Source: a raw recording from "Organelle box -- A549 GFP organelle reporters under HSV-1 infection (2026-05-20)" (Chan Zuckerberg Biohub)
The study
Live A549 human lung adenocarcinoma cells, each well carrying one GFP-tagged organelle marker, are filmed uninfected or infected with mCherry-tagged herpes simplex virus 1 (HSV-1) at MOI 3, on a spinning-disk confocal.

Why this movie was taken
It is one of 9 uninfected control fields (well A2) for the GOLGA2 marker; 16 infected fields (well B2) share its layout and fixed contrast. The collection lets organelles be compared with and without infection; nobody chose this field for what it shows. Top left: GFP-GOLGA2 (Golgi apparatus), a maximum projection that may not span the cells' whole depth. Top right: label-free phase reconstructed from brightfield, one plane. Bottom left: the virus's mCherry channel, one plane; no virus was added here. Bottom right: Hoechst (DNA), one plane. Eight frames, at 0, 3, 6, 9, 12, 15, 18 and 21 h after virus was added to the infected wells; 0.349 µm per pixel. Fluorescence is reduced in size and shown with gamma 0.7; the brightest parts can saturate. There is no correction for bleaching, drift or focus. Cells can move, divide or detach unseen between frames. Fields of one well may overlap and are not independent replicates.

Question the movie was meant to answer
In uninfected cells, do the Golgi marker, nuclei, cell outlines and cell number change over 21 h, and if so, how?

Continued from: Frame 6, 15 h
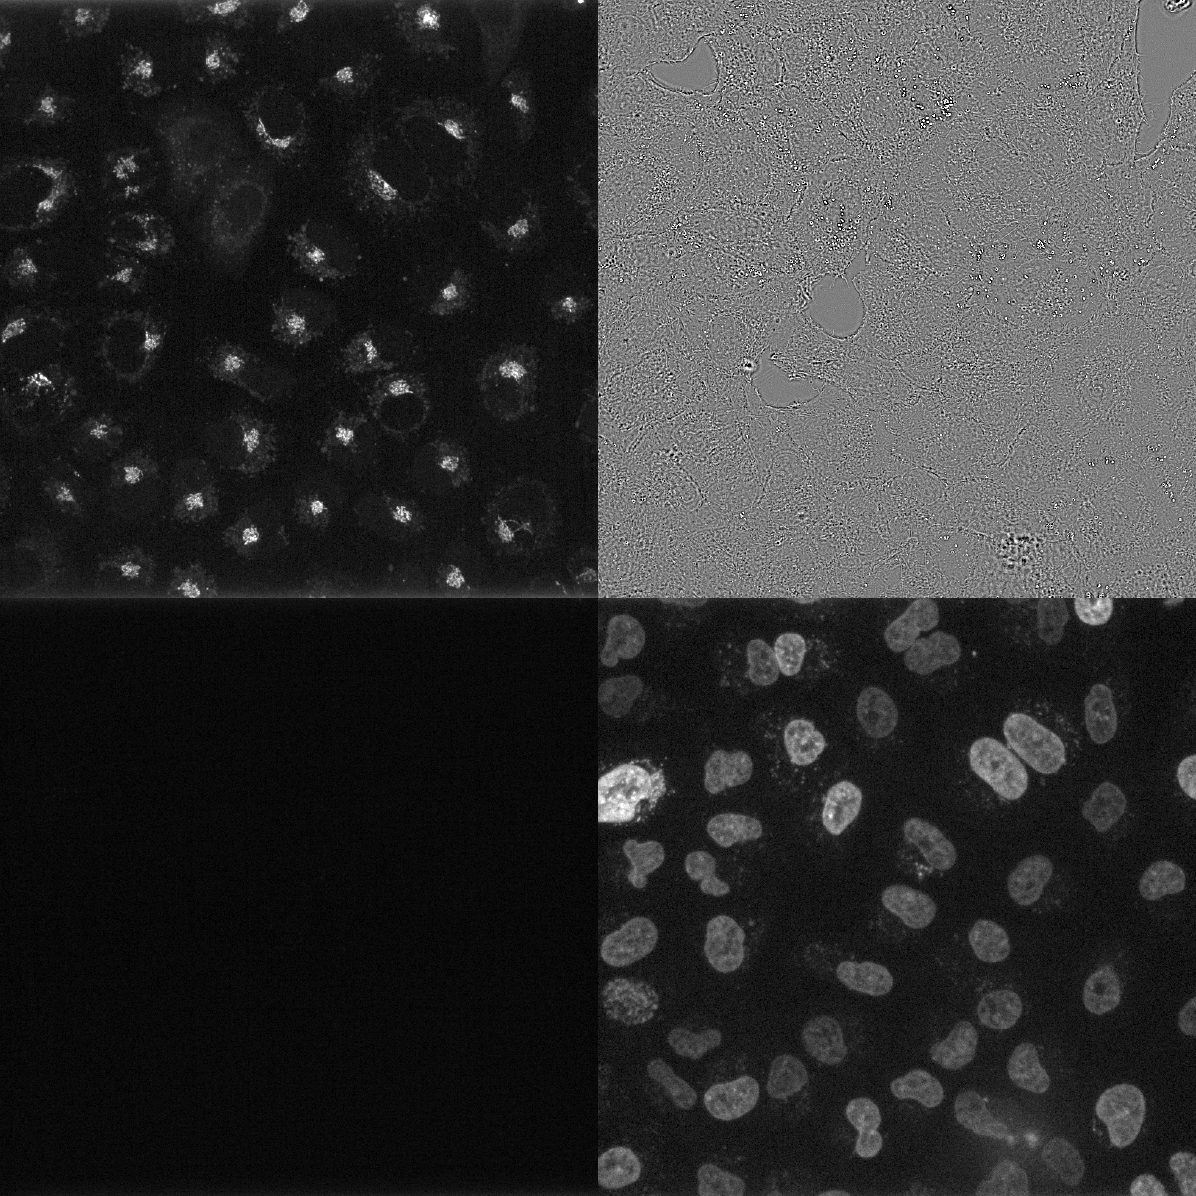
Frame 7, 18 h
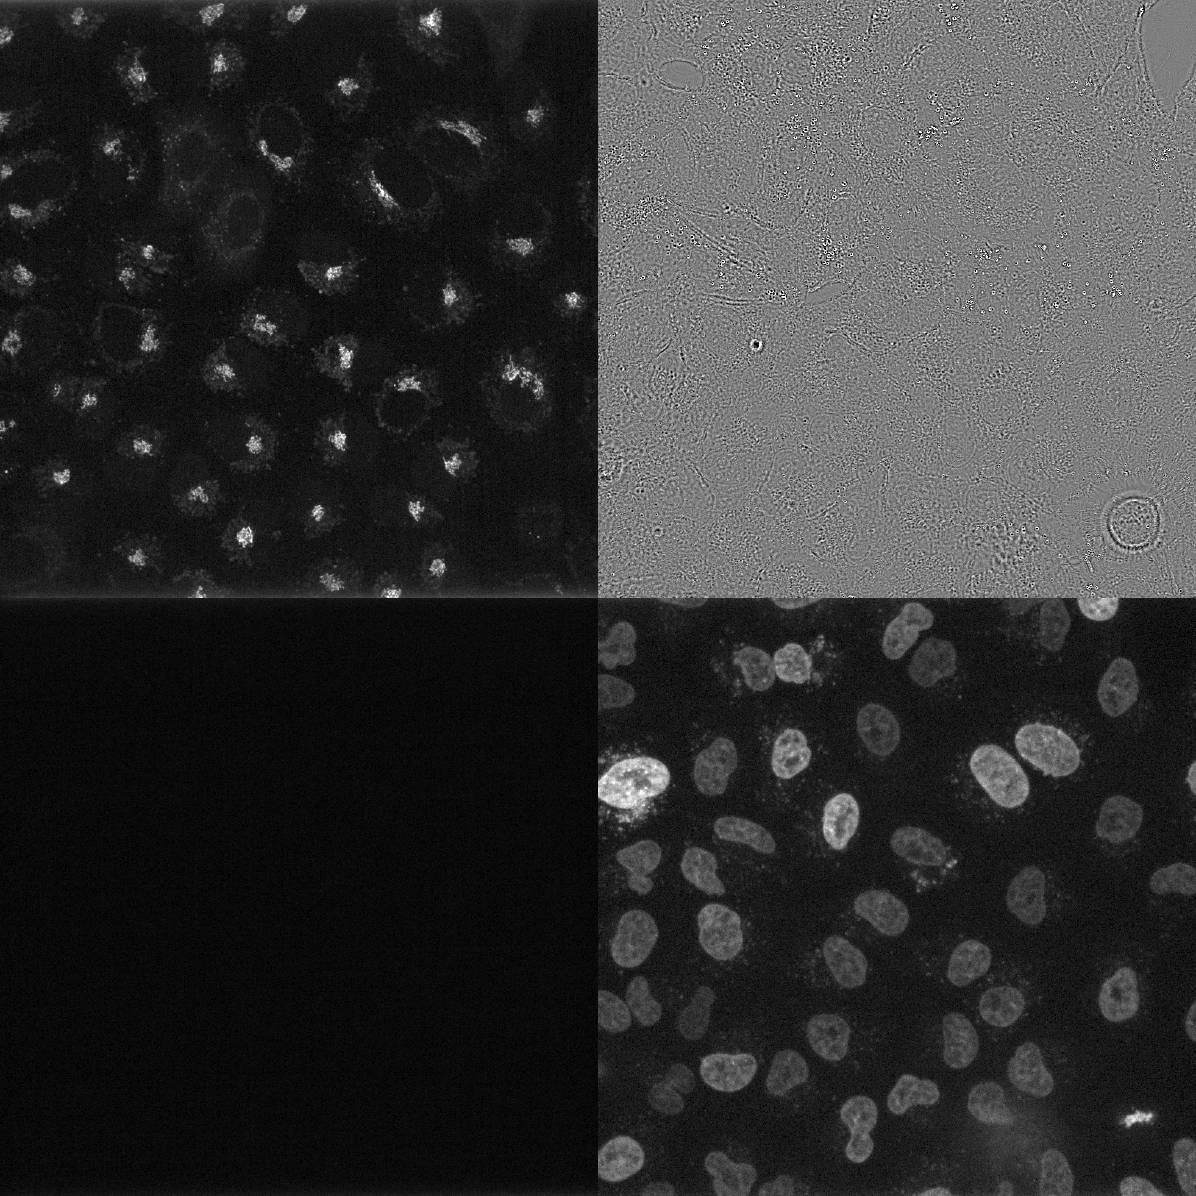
Proliferation continues even as the sheet closes. The clumped-chromatin cell on the left has been replaced by two adjoining small nuclei, each near its own small GOLGA2 cluster, so the prophase reading holds and its Golgi reassembled within 3 h. At the lower right, the large-nucleus cell whose Golgi was loose at 15 h has rounded up with its chromosomes on a metaphase plate. Its GOLGA2 is now only faint haze, fitting mitotic dispersal.

Spreading cells have sealed one central hole and narrowed the other to a slit about 15 µm long, and the upper-left gap to a similar small opening; open substrate remains at the upper right. Two large-nucleus neighbours at the upper right, each near 360 µm² in section against a median near 200, now carry Golgi stretched into arcs around the nucleus. This resembles the G2 loosening seen earlier, though the arcs could also reflect cell flattening. An upper-middle cell with an ordinary-sized nucleus has an arc too, so the shape does not need a large nucleus.

The two top nuclei have moved apart, further supporting separate daughters. The diffuse-GOLGA2 daughters still lack clusters at least 12 h after division, yet look healthy. The mCherry channel remains empty.

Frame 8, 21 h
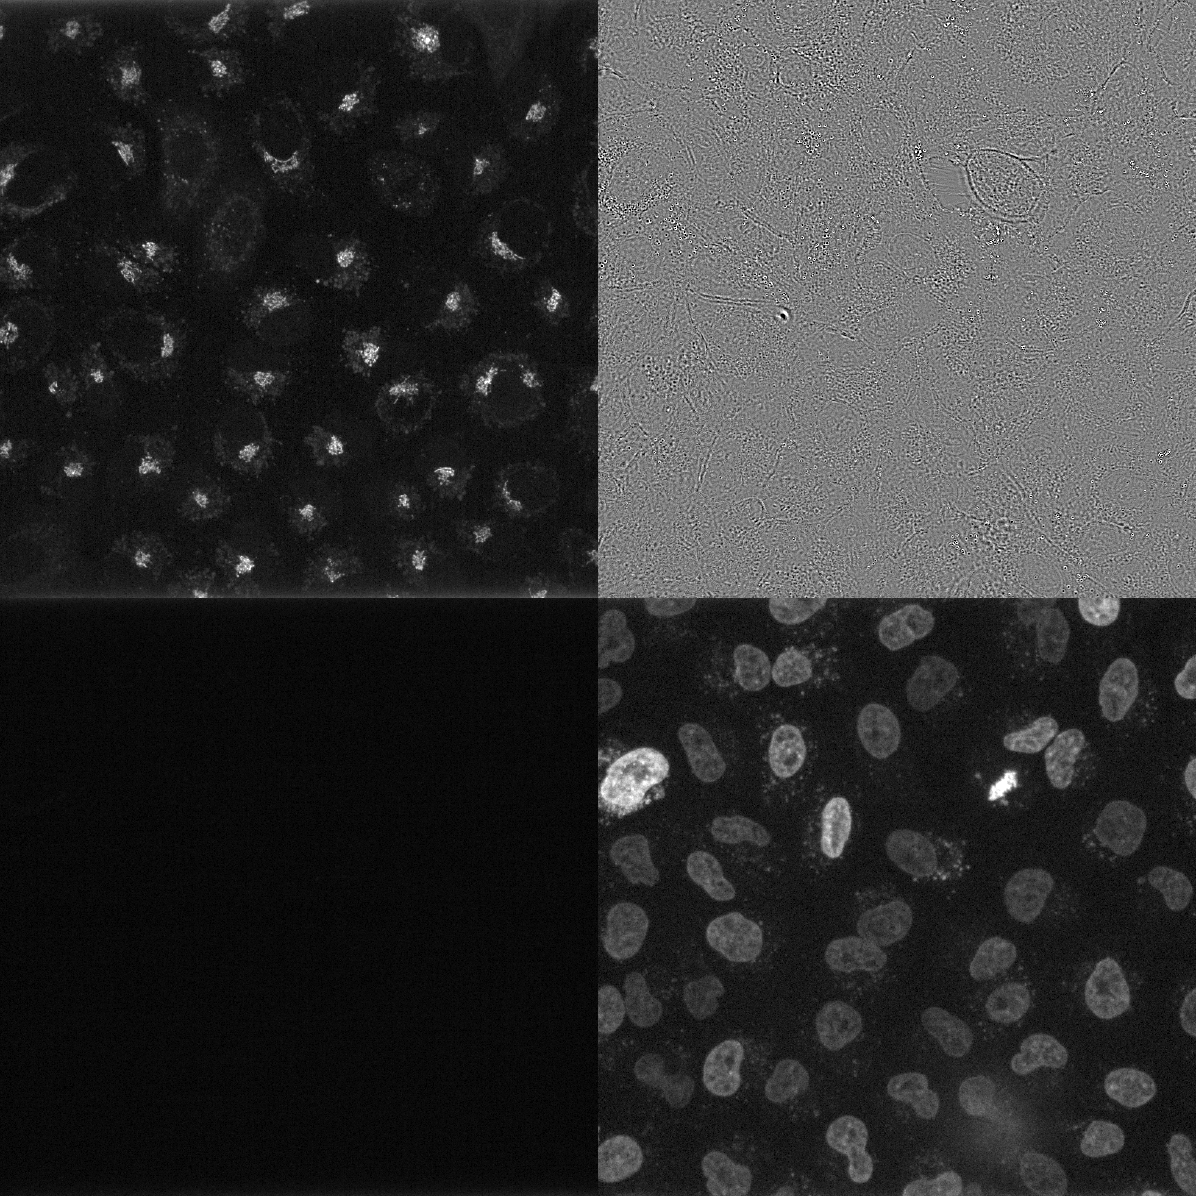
Two more large-nucleus cells entered or passed through mitosis, so the G2 reading of their arc-shaped Golgi holds. Of those neighbours at the upper right, one has yielded two smaller nuclei, each with a small GOLGA2 cluster. The other has rounded up with a metaphase plate, its arc dispersed into haze with puncta. Other arc-bearing cells remain in interphase, so an arc alone does not predict imminent division.

The lower-right metaphase cell has been replaced by two interphase nuclei; one has a compact Golgi, the other a stretched one, so daughters can differ in Golgi shape.

Spreading cells have closed the last visible gaps, yet division continues in the closed sheet. The diffuse-GOLGA2 daughters still lack clusters at least 15 h after dividing, and mCherry stays empty. Over 21 h, cell number rose while most Golgi stayed clustered or recovered after mitosis. Scattered or arc-shaped Golgi in infected wells therefore needs checking against cell-cycle stage.

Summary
These uninfected A549 cells grow, divide and crawl as an epithelial sheet. Most keep their GOLGA2-marked cis-Golgi in one cluster beside the nucleus. Before or during mitosis the ribbon loosens and disperses, so both daughters inherit Golgi material; each then rebuilds a cluster, probably by microtubule transport toward its centrosome.

At 0 h the sheet surrounded open substrate, and two probable newborn daughters at the top had scattered puncta that gathered by 3 h. Three cells had divided by 6 h. Two rounded cells with dispersed Golgi at 9 h had become four cells with clusters by 12 h, when two other cells were at metaphase. One of those plates had yielded two interphase cells with compact Golgi by 15 h. Spreading and cell addition shrank the central gap to two small holes by 15 h, left only a slit of it at 18 h and closed the last visible gaps by 21 h, with one cell still at metaphase. One lineage, and a separate cell at the top edge, never showed a GOLGA2 cluster.

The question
The movie answers clearly in kind, but only partly in amount. Cell number rose: from about 30 nuclei at 0 h to nearly 60 at 21 h, including cut-off ones and cells crossing the edges. Cell outlines changed from sheet edges around a gap to a closed sheet: open substrate fell from about 34% of the field at 0 h to 14% at 9 h, 2% at 15 h and essentially none at 21 h. Nuclei enlarged before some divisions, condensed in mitosis and returned smaller, and the median nuclear section shrank from about 260 to 200 µm² as cells multiplied. Median nuclear Hoechst fell by about 40%, as it did to varying degree in two other control fields; dye dilution or bleaching could explain this. The Golgi showed no lasting field-wide fragmentation; it dispersed transiently in mitosis (9–12 h) and took arc shapes in some cells, several with large nuclei. The mCherry channel stayed at background throughout, although it brightens strongly in an infected field. Three-hour sampling cannot time reassembly precisely, and this is one field.

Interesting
1. The cell with diffuse GOLGA2 and bright Hoechst at 0 h passed both traits to its daughters. Their Hoechst dimmed along with the field's, but at 21 h they were still about 1.6 and 2.2 times the median nucleus. This is not unique: the top-edge cell and cells in two other control fields, and in an infected-well field at 0 h, also pair bright Hoechst with no cluster, though some bright nuclei have a normal Golgi. A subpopulation may have lost or mistargeted the tag, or have an altered Golgi; weak dye efflux could explain the Hoechst, since ABCG2 exports it (PMC5113006). I am confident of the pattern, not the cause. Staining endogenous GM130 and giantin, and blocking ABCG2, would test this.

2. Arc-shaped Golgi preceded several divisions, but one upper-middle cell with an ordinary-sized nucleus kept its arc from 12 to 21 h without dividing. In RPE1 cells the Golgi is compact in G1, extends along the nucleus in S phase and largely encircles it in G2 (PMC7290758), so a long-lived arc could mark S phase rather than imminent mitosis; flattening is another possibility. I am moderately sure. A FUCCI or PCNA reporter, centrosome marker and three-dimensional imaging would separate these.

3. Hoechst puncta outside nuclei became more common around many cells: bright ones rose roughly tenfold over 21 h, while nuclei only about doubled. Two other control fields rose similarly, but the infected field examined did not. They could be dye in lysosomes, mitochondrial DNA or mycoplasma. I am confident of the increase, unsure of the identity. LysoTracker, a mitochondrial DNA stain, mycoplasma PCR and a late-stained control would distinguish them.

